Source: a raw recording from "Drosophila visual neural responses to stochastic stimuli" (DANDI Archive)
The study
The authors change ion channel or receptor expression in single cell types of the fruit fly motion-detection circuit, and image neurons in the optic lobe of living flies during visual stimulation. They ask how the timing of excitatory and inhibitory inputs to the direction-selective T4 and T5 cells sets speed tuning.

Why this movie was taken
It is one of many recordings made to measure visual responses in manipulated and control flies. This female carries RNAi against the sodium channel para in Mi1, an excitatory medulla input to T4. Mi1 expresses GCaMP6f (brighter when calcium rises; excitation 930 nm). One fluorescence panel. The clip is an excerpt, 0 to 59.69 s, 195 frames, each averaging 4 raw frames (about 0.31 s per frame), so faster changes are blurred. Times assume the stated 13 Hz; the series header says 3 Hz, taken to be an error. Visual stimuli were used in the session, but what was shown in this clip, and when, is not stored. Stored frames appear already motion-corrected; black margins, jumps, horizontal stripes or uniform flicker may be artefacts. Contrast is fixed, with 1 px smoothing; bleaching is not corrected. Scale is not recorded; the view may be rotated or mirrored. The clip was not chosen for its content and may be uneventful.

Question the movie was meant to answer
Does calcium fluorescence in Mi1 neurons with para RNAi change over time during the session, and if so where, when and how strongly?

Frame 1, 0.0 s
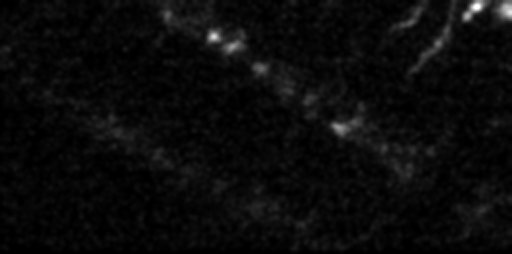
Mi1 neurons carry brightness-increase (ON) signals through the fly's medulla. From other work, each visual column has one Mi1, whose soma lies in the outer cortex and whose single neurite makes arbors in layers M1, M5 and M9–10. The photoreceptor-driven lamina cell L1 releases glutamate that inhibits Mi1. Light reduces that release, so Mi1 depolarises, calcium enters, and its M10 terminals release acetylcholine onto T4 dendrites. Para, the fly's voltage-gated sodium channel, probably boosts and speeds this largely graded signal. Its knockdown therefore asks whether weaker or slower Mi1 excitation changes T4 speed tuning, and GCaMP6f reports the calcium side of that chain.

Here the Mi1 arbors form two roughly parallel bands, as expected of repeated columns cut across their layers. One band breaks into separate bright clumps, probably arbors of individual columns, while the other is faint and diffuse. Which medulla layers these are cannot be settled from this frame. The thin processes and bright spots outside the bands may be neurites, or other labelled cells.

Calcium signal is low over most arbors and higher in a few. One frame cannot separate activity from unequal expression or focal depth, so this serves as a reference, not proven rest.

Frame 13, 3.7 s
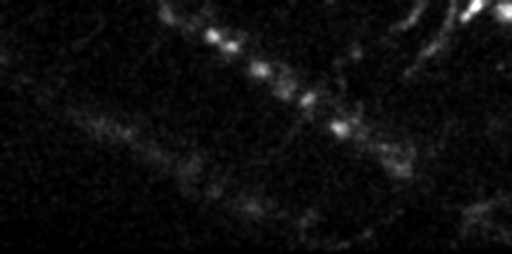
A run of neighbouring Mi1 arbors gains calcium late in this interval, and strongly. The arbor in the middle of the clumpy band is dim and diffuse until about 1.8 s, then brightens and tightens through 2.5, 3.1 and 3.7 s to more than twice its starting signal. The arbors between it and the bright pair rise with it, and the brightest arbor on its other side joins at 3.7 s. The pair itself only fluctuates, with a brief high at 2.2 s. The fainter band does take part: the stretch facing these arbors gains roughly two thirds over its starting signal, and the thin bent process outside the clumpy band brightens too.

A rise over one to two seconds fits graded depolarisation as L1's glutamatergic inhibition eases, with calcium channels still able to open despite para knockdown. One depolarising Mi1 should gain calcium in its neurite and in its arbors at both levels, as happens here. A faint fibre from the middle arbor toward the other band could be the columnar neurite joining them. Tissue moving into focus remains possible, though the pair and the dark tissue between the bands do not rise. Without stimulus timing, this cannot be called a visual response.

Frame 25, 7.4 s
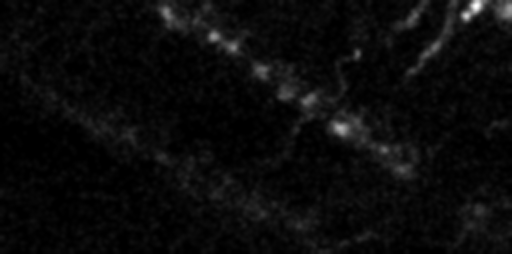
The Mi1 arbors that rose together stay high through most of this interval. The mid-band arbor, its neighbours, the brightest arbor and the facing stretch of the fainter band are jointly strong at 4.6 s. The brightest arbor drops for a moment at 4.9 s, then returns and is strong again at 6.5 and 7.1 s, while the compact arbor next to the bright pair loses signal after 4.9 s and stays lower. The mid-band arbor weakens around 6.2–6.8 s and rebounds at 7.1 s. The pair keeps its own course, dimming by 4.3 s and recovering by 6.5 s.

Maintained depolarisation could hold some calcium channels open for several seconds, with each column's L1 input shaping its own dips. The bent process outside the band fades and returns with the mid-band arbor, as expected if it is that Mi1's neurite, and the process running from the same arbor toward the fainter band is clear at 7.4 s, strengthening the case for one columnar cell. Focal shifts could add to the single-frame dips. What para knockdown does to this signal cannot be told without a control.

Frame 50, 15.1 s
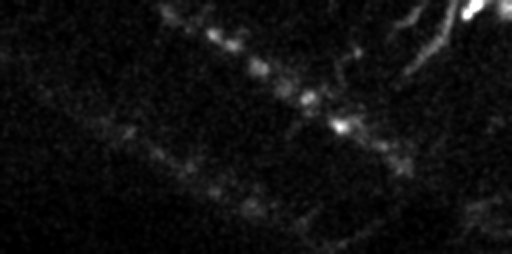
The Mi1 arbors lose their shared calcium signal and then regain it. The mid-band arbor falls from 8.0 s and the brightest arbor from 8.3 s, and both are near their floor by 9.2–9.8 s, at about half their earlier signal or less. The mid-band arbor recovers partly at 11.1 s; the brightest shows a brief rise at 12.9 s and a firmer one from 14.2 s. At 15.1 s both are strong again together with the arbors beside them. The bright pair follows a different course, dimming at 8.6 s and standing out at 9.8 and 12.9 s.

The fainter band falls and rises in step where it faces these arbors, clearly gaining signal by 15.1 s and resolving into separate spots. The bent process and the curved fibre outside the clumpy band return at the same time. Returning and then easing L1 inhibition could lower and raise calcium throughout these Mi1 cells, neurites included. A change of focal plane could also bring back several structures at once, but it would have to spare the pair. This is the second shared rise, roughly 10 s after the first, so a repeating drive becomes plausible; no stimulus record exists to confirm it.

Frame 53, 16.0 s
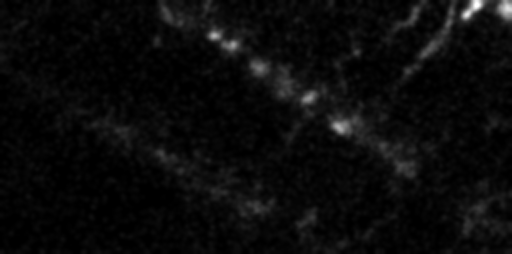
The Mi1 arbors come off the peak of 15.1 s but keep most of their calcium signal. The brightest arbor loses about a quarter by 15.4 s and then levels off, while its compact mid-band neighbour falls by a similar amount by 15.7 s. The bright pair softens at 15.7 s and sharpens again. At 16.0 s both main arbors still stand well above their low level near 9–10 s, and so does the stretch of fainter band facing them, even though its separate spots have blurred.

A transient followed by a lower plateau is what Mi1 calcium does at light onset in other work [PMC13211874], so partial calcium extrusion during continued depolarisation could produce this. The curved fibre and the bent process outside the band fade too, as they would if they are neurites of the same cells. The thin process from the mid-band arbor toward the fainter band stays visible without brightening. A slight refocus could contribute to so fast a step, but it is not needed to explain a fall of this size.

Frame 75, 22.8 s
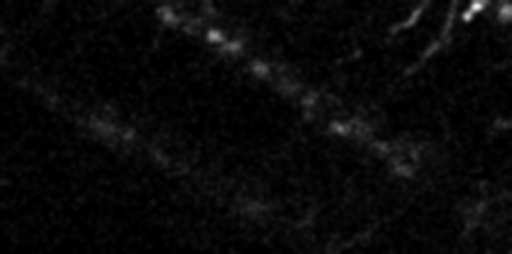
The shared Mi1 calcium signal stays high until about 17.8 s and then falls across several columns. The brightest arbor and its mid-band neighbour both drop at 18.2 s; the neighbour is nearly lost by 19.4 s, while the brightest arbor lingers at a middle level before reaching its floor by 20.3 s. At that moment the neighbour rebounds briefly with the two arbors beside it, while the brightest arbor stays low, so the columns are not locked together. The bright pair fluctuates but keeps much of its signal.

The curved fibre outside the band falls with the brightest arbor. The bent process fades with the mid-band arbor and flickers back with it at 20.3 s, as does the fainter band facing it. Such matching is expected if each fibre and arbor belong to one Mi1, depolarising on its own L1 input. Returning L1 inhibition could therefore close calcium channels cell by cell while pumps clear calcium. Tilt cannot be excluded, but it would have to separate adjacent cells in this particular way. Neither bleaching nor overall light fits, because the pair and the background do not decline with them.

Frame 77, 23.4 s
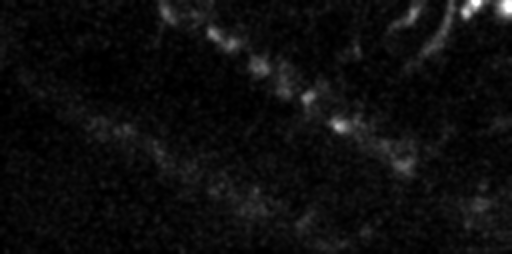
Mi1 arbors over most of the clumpy band regain calcium signal within about 0.6 s. The mid-band arbor, diffuse at 22.8 s, tightens by 23.1 s and has about doubled by 23.4 s, while the brightest arbor rises through both steps and the arbors on either side of these two also gain. The bright pair does not join them. The fainter band rises where it faces the gaining arbors, by close to a doubling of its weak signal, and the curved fibre outside the clumpy band brightens strongly.

Depolarisation of neighbouring columns as L1's inhibition eases could produce a rise this fast, since GCaMP6f responds within a few hundred milliseconds, and calcium entering whole Mi1 cells would light neurite and both arbors together. A change in focal plane could also brighten several structures, but the pair's independence argues against the whole tissue moving. This is the third shared rise, about 10 s after the one that led to the 15.1 s peak, so a regular drive such as repeated stimulus epochs looks more likely, though none is recorded.

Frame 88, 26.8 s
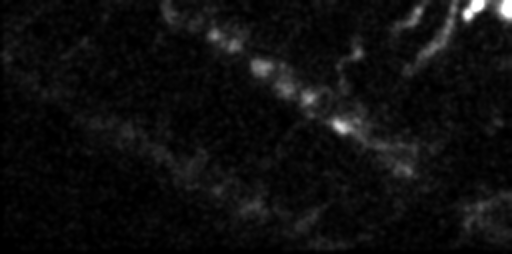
The Mi1 arbors hold the calcium signal regained at 23.4 s for more than three seconds. The brightest arbor is strongest at 25.2 s, sags at 26.2–26.5 s and returns by 26.8 s, and its mid-band neighbour sags at 25.8–26.2 s and ends at its highest. The two arbors between that neighbour and the bright pair end brighter, one of them tightening into a clump only at 26.8 s. The pair fluctuates without joining. The fainter band dips with the arbors and recovers with them, so it ends about where it began.

Graded depolarisation could keep some calcium channels open and hold calcium up in these columns, with a short dip as inhibition briefly returned. The curved fibre dims and returns with the brightest arbor and the bent process peaks with the mid-band arbor at 26.8 s, as they would if they are neurites of those cells. A change in overall light is unlikely because the background and the pair show no matching dip; slight focal movement remains possible. Whether para knockdown alters this hold cannot be judged here.

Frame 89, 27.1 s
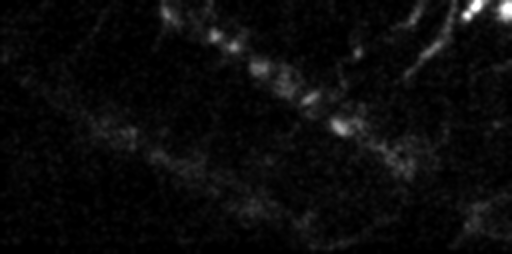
Most Mi1 arbors lose about a fifth to a quarter of their signal in one 0.3 s step, while the bright pair hardly changes. The brightest arbor comes off its peak, the mid-band neighbour falls and turns from a compact spot into a short oblique streak, and the next arbors toward the pair loosen and dim. The fainter band facing them falls as well, and so do the bent process and the curved fibre outside the clumpy band.

A brief fall in calcium across these columns could dim GCaMP6f this fast, and the same loss along arbors and neurites fits signal falling throughout each cell. Calcium loss alone would not turn a spot into a streak, so a small movement during the frame probably contributes to the change in outline. The unchanged pair argues against the whole plane shifting far. All of these arbors remain above their low level near 22 s, so the step is a partial drop within the high phase. No effect of para knockdown can be read from it.

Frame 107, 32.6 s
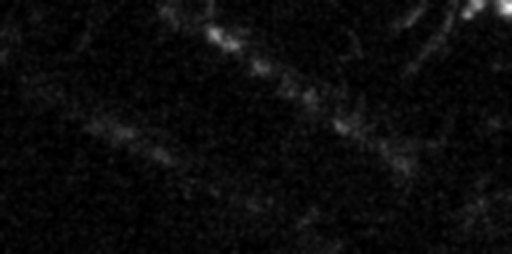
The Mi1 arbors make one more peak and then lose their shared calcium signal. The brightest arbor is strongest at 27.7 s, falls through 28.3 s and is near its floor by 29.8 s; after a slight rebound at 31.4 s it is weakest at 32.6 s. Its mid-band neighbour peaks as a bright streak at 28.0 s and is diffuse from about 28.6 s. The bright pair also dims after 28 s, but it recovers on its own at 32.6 s, brightening into one merged clump.

The fainter band falls where it faces the fading arbors, yet at 32.6 s it gains signal across from the pair. If the bands are two layers of the same columns, that is what a local depolarisation would look like: calcium rising in both arbors of the pair's columns while L1 inhibition keeps it low farther along. The curved fibre and bent process outside the band fade over the same seconds as the arbors they resemble in timing. A tilt could imitate this opposite change in a single frame. Neither explanation isolates an effect of para knockdown.

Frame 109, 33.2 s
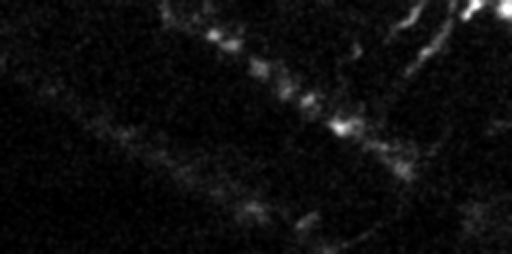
The Mi1 arbors that had faded by 32.6 s regain calcium signal within about 0.6 s. The brightest arbor more than doubles by 32.9 s and broadens, its mid-band neighbour passes from a short oblique streak to a compact spot at 33.2 s, and the arbors on both sides strengthen. The bright pair keeps roughly the same signal but separates from one clump into two spots.

The fainter band gains sharply where it faces the brightest arbor and loses some signal opposite the pair, and a thin curved neurite near its end brightens. The curved fibre outside the clumpy band rises with the brightest arbor, and the bent process more weakly with the mid-band arbor. Eased L1 inhibition depolarising these columns would add calcium in neurites and both arbors at once, and GCaMP6f is fast enough to report it. The newly clear neurites could also mean a slight change of plane, but the pair's steady signal limits that. Shared rises have now come near 3, 13–14, 23 and 33 s, a spacing of about 10 s, which points to a regular drive, perhaps repeated visual stimulation. No effect of para knockdown can be separated without a control.

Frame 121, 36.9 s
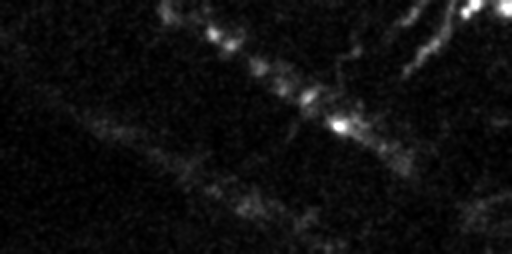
The Mi1 arbors stay in a high-calcium phase, and the brightest arbor climbs through it in steps. It is reduced at 33.8–34.2 s, strong from 35.1 to 36.0 s, drops at 36.3 s and is at its highest so far at 36.9 s. Its mid-band neighbour stays compact and strong. The bright pair dims at 33.5–33.8 s, fluctuates, and by 36.9 s is bright as well. The fainter band shares the gain, most of all where it faces the brightest arbor, which is also at its highest at 36.9 s.

The drop at 36.3 s separates two cells: the brightest arbor and the curved fibre dim, while the mid-band arbor and the bent process are both strong. That fits each fibre being the neurite of its own Mi1, with graded depolarisation set column by column, better than it fits one tissue movement dimming everything. The short process from the mid-band arbor toward the fainter band reappears, again consistent with a columnar neurite. Small focal shifts probably still blur single frames. No para effect can be isolated.

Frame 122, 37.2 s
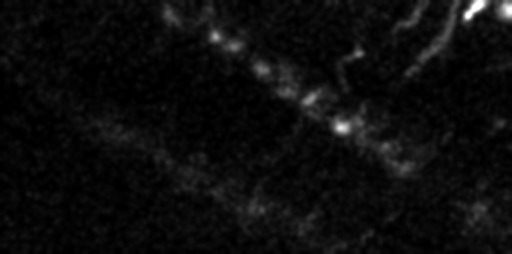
The Mi1 arbors step down from the peak at 36.9 s but stay in their high-calcium phase. Within 0.3 s the brightest arbor loses nearly a third of its signal, and its mid-band neighbour about a quarter as it stretches into an oblique streak. The bright pair drops by a similar amount, ending the moment when all were high together. Even so, the two main arbors remain far above their low level near 32 s.

Calcium extrusion could dim GCaMP6f this fast. The curved fibre outside the band falls with the brightest arbor, and the fainter band loses some signal too, as if calcium fell along whole cells. The bent process becomes continuous and crisp at the same moment, and the arbors beyond the brightest one resolve into separate clumps, so a small shift of the tissue probably adds to the change. The short process from the mid-band arbor toward the fainter band becomes less distinct. One step of this kind does not decide between the two, and no effect of para knockdown can be read from it.

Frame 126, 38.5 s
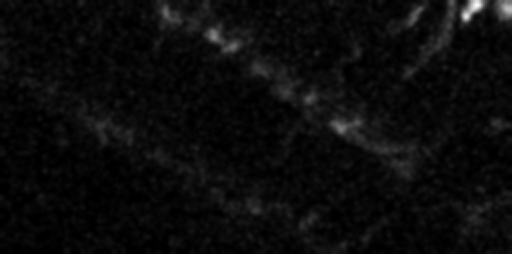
The Mi1 arbors leave their high-calcium phase, the mid-band arbor first. It holds through 37.8 s and drops at 38.2 s. The brightest arbor dims a little at 37.5 s, is strong at 38.2 s, then abruptly becomes a weak, branched outline at 38.5 s. The next two arbors toward the bright pair also fade, but the pair recovers from a dip at 37.5 s and keeps much of its signal, so the loss covers only part of the band.

The fainter band falls too where it faces these arbors, losing about two fifths of its signal facing the mid-band arbor, and the bent process fades with that arbor. Returning L1 inhibition could close calcium channels in these Mi1 cells while pumps clear calcium, ending a high phase of about five seconds like the earlier ones. As the brightest arbor loses its core, a smooth fibre running from it along the band becomes clearer; a trace of it shows at 37.8 s, when that arbor is still strong. Movement may help reveal it. No para effect can be separated.

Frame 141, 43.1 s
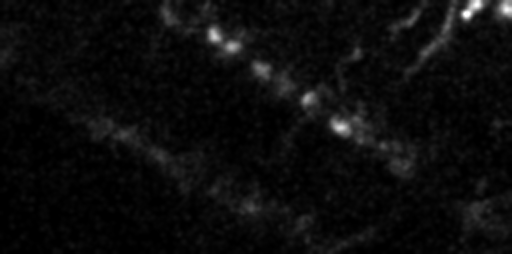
The Mi1 arbors stay mostly at their low calcium level for about four seconds, then rise together. The brightest arbor makes a short rebound near 39.4 s and sinks again; its mid-band neighbour flickers around a low level; the arbor between the neighbour and the one beside the pair stays diffuse throughout. The arbor beside the pair strengthens from about 41.2 s and the bright pair from 42.5 s. At 43.1 s the pair, the arbor beside it, the mid-band arbor and the brightest arbor are all high at once.

The fainter band gains modestly at the end, including the stretch across from the pair, and the curved fibre brightens with the brightest arbor. Eased L1 inhibition across several columns could depolarise them together and let calcium in, even with para reduced. The start of this rise comes about 10 s after the one at 33 s, the fifth at that spacing, so an external or circuit rhythm explains the timing better than chance refocusing. Some sharpening of fibres at 43.1 s may still be focal. The smooth fibre along the band at 38.5 s is gone by 39.4 s.

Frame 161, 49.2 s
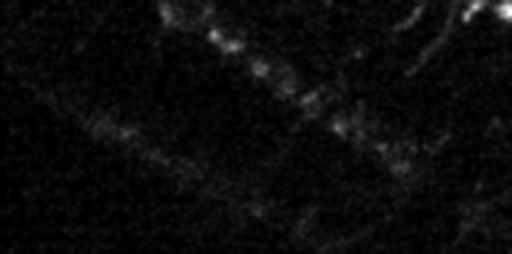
The Mi1 arbors hold high calcium for about five seconds, then lose it within roughly two. The brightest arbor stays strong through 47.4 s, drops by 48.3 s and is weak by 49.2 s. Its mid-band neighbour is near its highest from 43.7 to 46.2 s, becomes an oblique streak, and fades from 48.0 s. The arbors between it and the bright pair follow, the one beside the pair peaking at 46.5 s. The pair runs on its own schedule, peaking at 44.3 s, dimming by 44.9 s and recovering at 47.7–48.0 s, just before the others fall.

Sustained depolarisation followed by returning L1 inhibition would give this plateau and decline, with pumps clearing calcium at the end. The fainter band rises and falls with the arbors it faces, the bent process follows the mid-band arbor and the curved fibre the brightest one, as expected for whole columnar cells. A short neurite beyond the far end of the clumpy band shows at 49.2 s, so some change of plane is possible. The pair's recovery makes uniform bleaching unlikely. No para effect can be separated.

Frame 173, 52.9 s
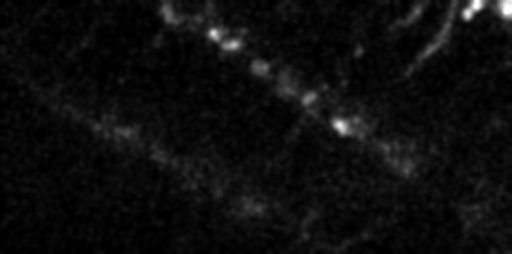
The Mi1 arbors spend most of this interval low, and regain calcium together only at its end. The brightest arbor makes short rises at 50.5 and 52.0 s, falling back each time, and is firmly strong at 52.9 s. Its mid-band neighbour stays weak with small flickers and becomes compact at 52.9 s. The bright pair does the opposite: it dips at 50.5 s, climbs from 51.1 s and is at its highest at 52.6 s, while the others are still low.

The fainter band gains along its length at 52.9 s, and at 50.5 s mainly where it faces the brightest arbor. Eased L1 inhibition could depolarise each column at its own time, and GCaMP6f could follow rises this fast; the pair's columns then seem to receive a different input from those farther along. The joint rise again comes about 10 s after the last. The mid-band arbor's short process toward the fainter band reappears at 52.9 s, and a trace of the smooth fibre along the band shows at 51.1 s. The recovery argues against bleaching as the cause of the earlier loss, but isolates no para effect.

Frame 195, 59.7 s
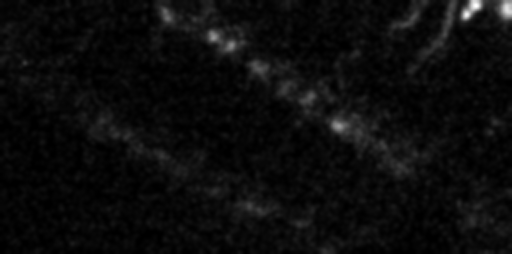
The Mi1 arbors complete a sixth high-calcium phase and return to their low level. The brightest arbor is strongest at 54.2 and 54.8 s, strong again at 56.9 s, lower from 57.2 s and near its floor from 58.8 s. Its mid-band neighbour has a last peak at 58.2 s and has fallen by 58.8 s, together with the bent process. The bright pair dims near 55.1 s, is high again by 56.9 s and falls late. The curved fibre follows the brightest arbor, and the fainter band facing it rises and falls with it.

Returning L1 inhibition could close calcium channels in these columns, each on its own detailed timing. Bleaching is not the cause, because the final low level is no lower than the first.

Over the minute, neighbouring Mi1 columns and their neurites rise and fall together six times, about 10 s apart and about five seconds high each time, while the bright pair does not follow. The regularity suggests repeated stimulation, perhaps with some focal movement on top. Stimulus timing would be needed to call it a visual response, and matched controls to see a para effect.

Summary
Mi1 carries ON signals from lamina to T4. From other work, light reduces L1's glutamate release, which relieves inhibition of Mi1; Mi1 then depolarises, calcium enters and its terminals release acetylcholine onto T4. Full-field light gives Mi1 a calcium transient and then a plateau [PMC13211874]. Para knockdown should weaken or slow this chain, while GCaMP6f reports calcium.

Here, one band of Mi1 arbors stayed clumpy, with separate spots that are probably individual columns, and a second stayed fainter and more diffuse. Most arbors of the clumpy band rose and fell together six times, about 10 s apart, with high phases near 3–8, 13–18, 23–28, 33–38, 43–48 and 53–58 s. The facing part of the fainter band and fibres outside the bands changed with them, while the bright pair followed its own course. Each column added its own faster fluctuations. There was no lasting decline over the minute.

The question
Yes. Fluorescence in the Mi1 arbors changes over time with a regular period of 9.8–10 s. In the brightest arbor and its mid-band neighbour the high phases average about 1.6 times the low phases; the facing stretch of the fainter band reaches about 1.35 times, and the bright pair about 1.05 times with no detectable 10 s rhythm. The frames at 32.6, 33.2 and 38.5 s show a rise and the fall that follows; those at 43.1 and 49.2 s show another high and low.

Calcium is the likelier source. The arbors largely keep their spatial pattern as they brighten, their small in-plane movement does not explain the brightness, the background does not cycle, and the pair is spared. Focal movement may still add to single-frame changes. A repeated visual stimulus would explain the timing: a control fly and a receptor-knockdown fly of the same dataset show a similar period. Another para-knockdown fly shows no such rhythm and a third shows slow, less regular swings. Without stimulus times and matched recordings, neither a visual response nor a para effect can be judged.

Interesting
1. The mid-band arbor fluctuates with the bent process, and the brightest arbor with the curved fibre, even in fast changes such as at 36.3 s, and each pairs with its own stretch of the fainter band. These are probably two columnar Mi1 cells seen whole. Fairly sure. Test: label single cells, or photoactivate one, and trace them in a z-stack.

2. The bright pair does not follow the 10 s rhythm, and the fainter band opposite it partly follows the pair, as at 32.6 s. These columns may view a part of space the stimulus did not drive, or respond less. Sure of the difference, unsure of the cause. Test: map receptive fields with local flashes.

3. A smooth fibre runs along the clumpy band from the brightest arbor at 38.5 s, fainter at 37.8 and 51.1 s. Mi1 neurites should run mainly across layers, so it could be a labelled tangential cell or an obliquely cut neurite. Fairly sure it is real, unsure of its identity. Test: z-stacks and sparse labelling.

